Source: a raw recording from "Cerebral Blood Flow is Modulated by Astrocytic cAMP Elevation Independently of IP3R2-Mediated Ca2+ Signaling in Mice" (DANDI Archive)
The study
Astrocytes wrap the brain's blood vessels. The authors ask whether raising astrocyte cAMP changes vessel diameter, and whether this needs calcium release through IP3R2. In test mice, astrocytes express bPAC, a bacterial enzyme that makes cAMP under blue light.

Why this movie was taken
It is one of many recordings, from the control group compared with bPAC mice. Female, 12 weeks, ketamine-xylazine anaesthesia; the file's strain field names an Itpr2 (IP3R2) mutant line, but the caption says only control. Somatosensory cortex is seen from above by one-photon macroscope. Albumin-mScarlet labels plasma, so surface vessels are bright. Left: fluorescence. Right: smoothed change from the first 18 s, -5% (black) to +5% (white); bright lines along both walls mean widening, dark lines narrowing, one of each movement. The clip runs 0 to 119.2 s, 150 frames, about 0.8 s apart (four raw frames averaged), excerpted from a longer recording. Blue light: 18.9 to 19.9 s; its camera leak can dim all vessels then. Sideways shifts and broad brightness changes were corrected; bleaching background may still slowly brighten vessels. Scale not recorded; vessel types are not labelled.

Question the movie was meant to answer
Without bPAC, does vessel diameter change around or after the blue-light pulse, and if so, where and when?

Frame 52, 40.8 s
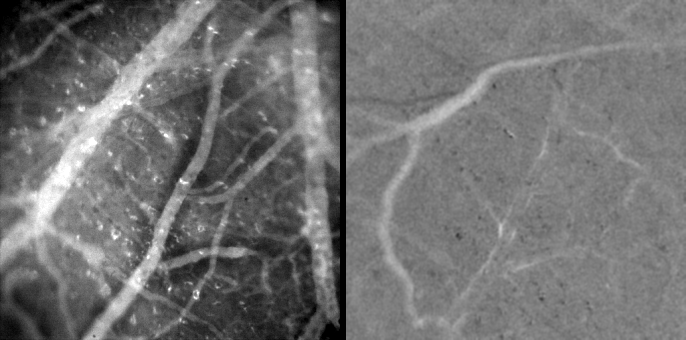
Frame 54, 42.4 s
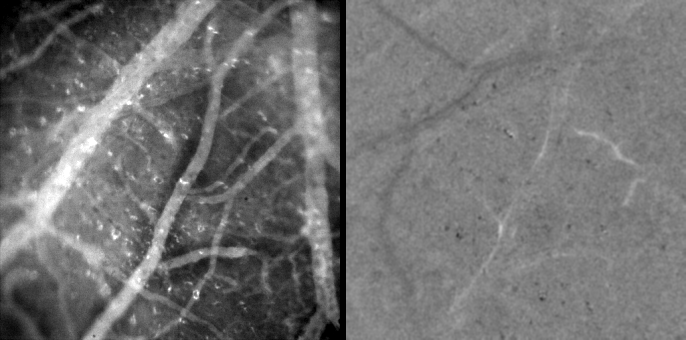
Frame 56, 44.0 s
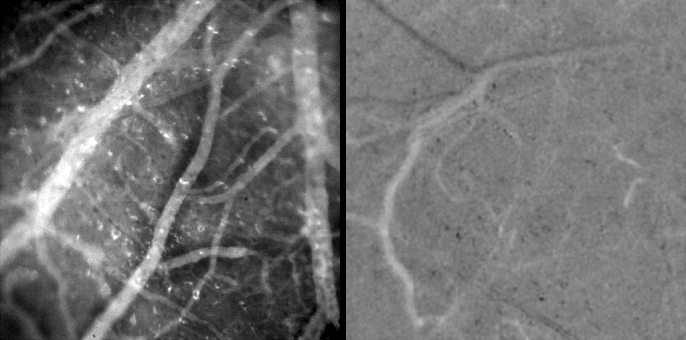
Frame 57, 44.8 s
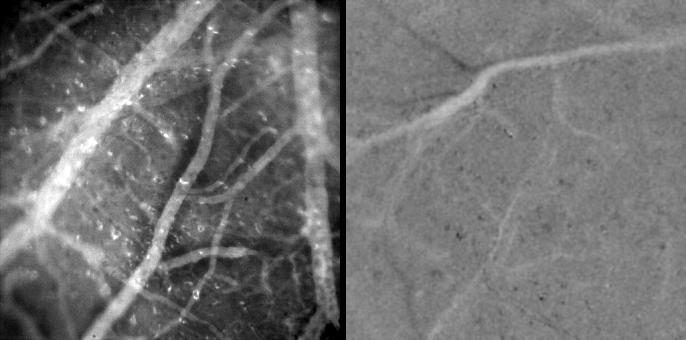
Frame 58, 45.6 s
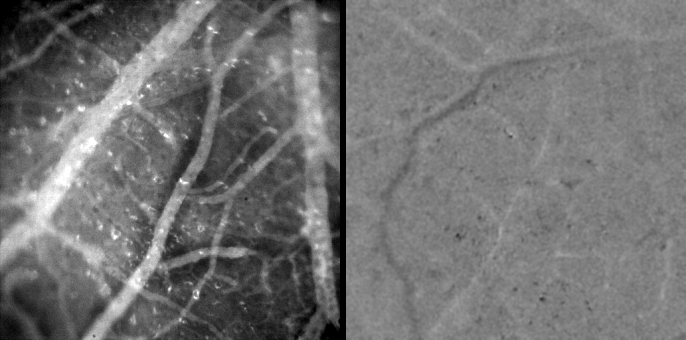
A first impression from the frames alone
Bright and dark stretches of blood seem to travel as discrete slugs through the suspected meningeal vein. Seen: the branch and main path are bright at 40.8 s and slightly dark at 42.4 s. The branch is bright first at 44.0 s, the main path is brightest at 44.8 s with the branch almost cleared, and both are dark at 45.6 s. Notes record the same branch-then-main order at 97.6-98.4 s and 100.8-101.6 s. Known: plasma albumin is excluded from red cells, so lumen brightness falls as red-cell fraction rises. Inference: alternating plasma-rich and red-cell-rich blood, perhaps from stop-and-go flow or red-cell aggregation upstream under anaesthesia. The vessel is almost invisible in the fluorescence view, so a change of a few percent there may mean a much larger change in its own content. Heartbeat or breathing sampled every 0.8 s could mimic the order.

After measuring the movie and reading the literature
Light and dark blood slugs keep their lanes
In a faint vein crossing over the mouse brain surface, stretches of blood that look brighter or darker arrive from separate side branches and move downstream, staying in side-by-side lanes after the branches merge.

What cannot be tested here comes first: there is no red-cell label, no breathing or heart record, no depth and no frame before averaging. The movie can show that blood content moves, not what it consists of or why it varies.

A faint vessel crosses the bright brain-surface vessels and is the strongest structure in the frame-to-frame change. The first reader saw bright and dark stretches pass from its descending branch into its main path. That is correct: the branch peaks in frame 56, the main path in frame 57. Displaced paths show roughly a tenth of the variation, and the unsmoothed left panel agrees.

The signal travels. In 11 of 15 branch events the trunk peaks exactly one frame later; 3 have no match and 1 is later still. The delay to the far trunk is 0.66-0.79 s from 0.12 to 0.60 Hz, though shorter in the slowest band. Four-frame averaging of a synchronous signal does not create such a lag. Shift correction, smoothing and excerpting cannot create one either (inference), and travel precedes the light.

The junctions are decisive. The upper-left tributary marks the upper edge of the trunk in 9 of 9 events; the descending branch marks the centre and lower side one frame later in 13 of 15. A side vessel brightens the branch more below than above its junction in 7 of 9. Lane separation weakens downstream. Widening, a pressure pulse or image motion would not do this. Converging streams make it a vein (inference); dura is likely, given the laboratory's thinned-skull preparation, but unproven.

Alternating plasma-rich and cell-rich blood is the best reading, because the label is made steadily and red cells are dark in it. The reader's upstream causes, stop-and-go flow or aggregation, are untested. One measurement bears on this: 44% of branch power lies near 0.3 Hz, so a true or aliased breathing or heart rhythm may time the slugs even though it cannot explain the lanes. Alternating feeders and unstable red-cell splitting, predicted in models, also fit.

Directional travel recurs in 2 of 5 other movies, another field of this mouse and one bPAC mouse; it is marginal in one and untraced in two. All animals were anaesthetised with ketamine-xylazine. Lanes were counted in one vein only.

The source paper was not readable. The nearest paper opened, PMC10487464, uses the same preparation for arteriole diameter. The ingredients are ordinary physiology; their combination in a superficial vein was not found in print. Brightness change in such crossing vessels should not be read as diameter change.

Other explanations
1. Vessel widening or pressure pulse (about 3%). Against: lanes, progressive delay, single-hump profile. For: walls of thin vessels cannot be resolved.
2. Heartbeat or breathing sampled every 0.8 s mimicking the order (about 4% as full explanation). For: 44% of branch power at 0.28-0.36 Hz. Against: near-constant delay from 0.12 to 0.60 Hz; two tributaries with different signals (-0.21) in separate lanes. As a driver of slug timing it is open, perhaps 40%.
3. Motion, focus or bone optics (about 2%). For: sharpness correlation 0.36-0.39. Against: displaced paths flat, shift about 0.02-0.03 px, lanes.
4. Shifting flow split, moving lane boundaries without changing contents (about 10% for the trunk signal). Against: tributaries change along their own length. May act upstream.
5. Content other than red-cell fraction, such as shear-dependent red-cell arrangement or white-cell clumps (about 20%). Not excluded.

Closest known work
Nearest opened: PMC10487464 (passages): same label, thinned skull and macroscope, dural vessels stated visible. Differs: arteriole diameter only in the passages read. What is left as new is the travelling, lane-keeping brightness in a crossing vein.
PMC9606131 (passages): the label; red cells are dark stripes in capillaries, timed by cross-correlation. Same contrast principle; single capillaries, two-photon.
PMC9270315 (passages): theory of self-sustained flow and haematocrit oscillations, citing in vivo and in vitro reports. Possible upstream cause; no dural veins.
PMC6277127 (passages): simulated uneven haematocrit in mouse cortex; spatial, not moving slugs.
PMC10944460 (passages): parallel venous streams that are separate vessels, not lanes in one lumen.
PMC5595162 (passages): thinned-skull imaging of dural vessels; no slugs in the passages read.
From established knowledge, not checked here: unmixed side-by-side streams after venous junctions, as in laminar filling of retinal veins on angiography.

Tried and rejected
Whole vessel brightening at once: rejected; simulation of 0.8 s averaging keeps a synchronous signal at lag 0 (0.97; 0.16 at +1) and a true 0.8 s delay at +1 (0.97). Wall movement: rejected. Shift and focus: insufficient. Aliased rhythm as sole cause of the order: disfavoured, but a band near 0.3 Hz is real, so my first view of a broad spectrum is withdrawn. Light as trigger: not required; branch variability rises from 0.31% early to about 0.6% after frame 52, cause unknown, no such rise in the other field of this mouse. Delay within the short upper-left tributary is only about 0.02-0.34 s and inconsistent, so direction there rests on the lanes. Absolute speed: no scale. Six literature searches gave nothing on slugs in dural veins.

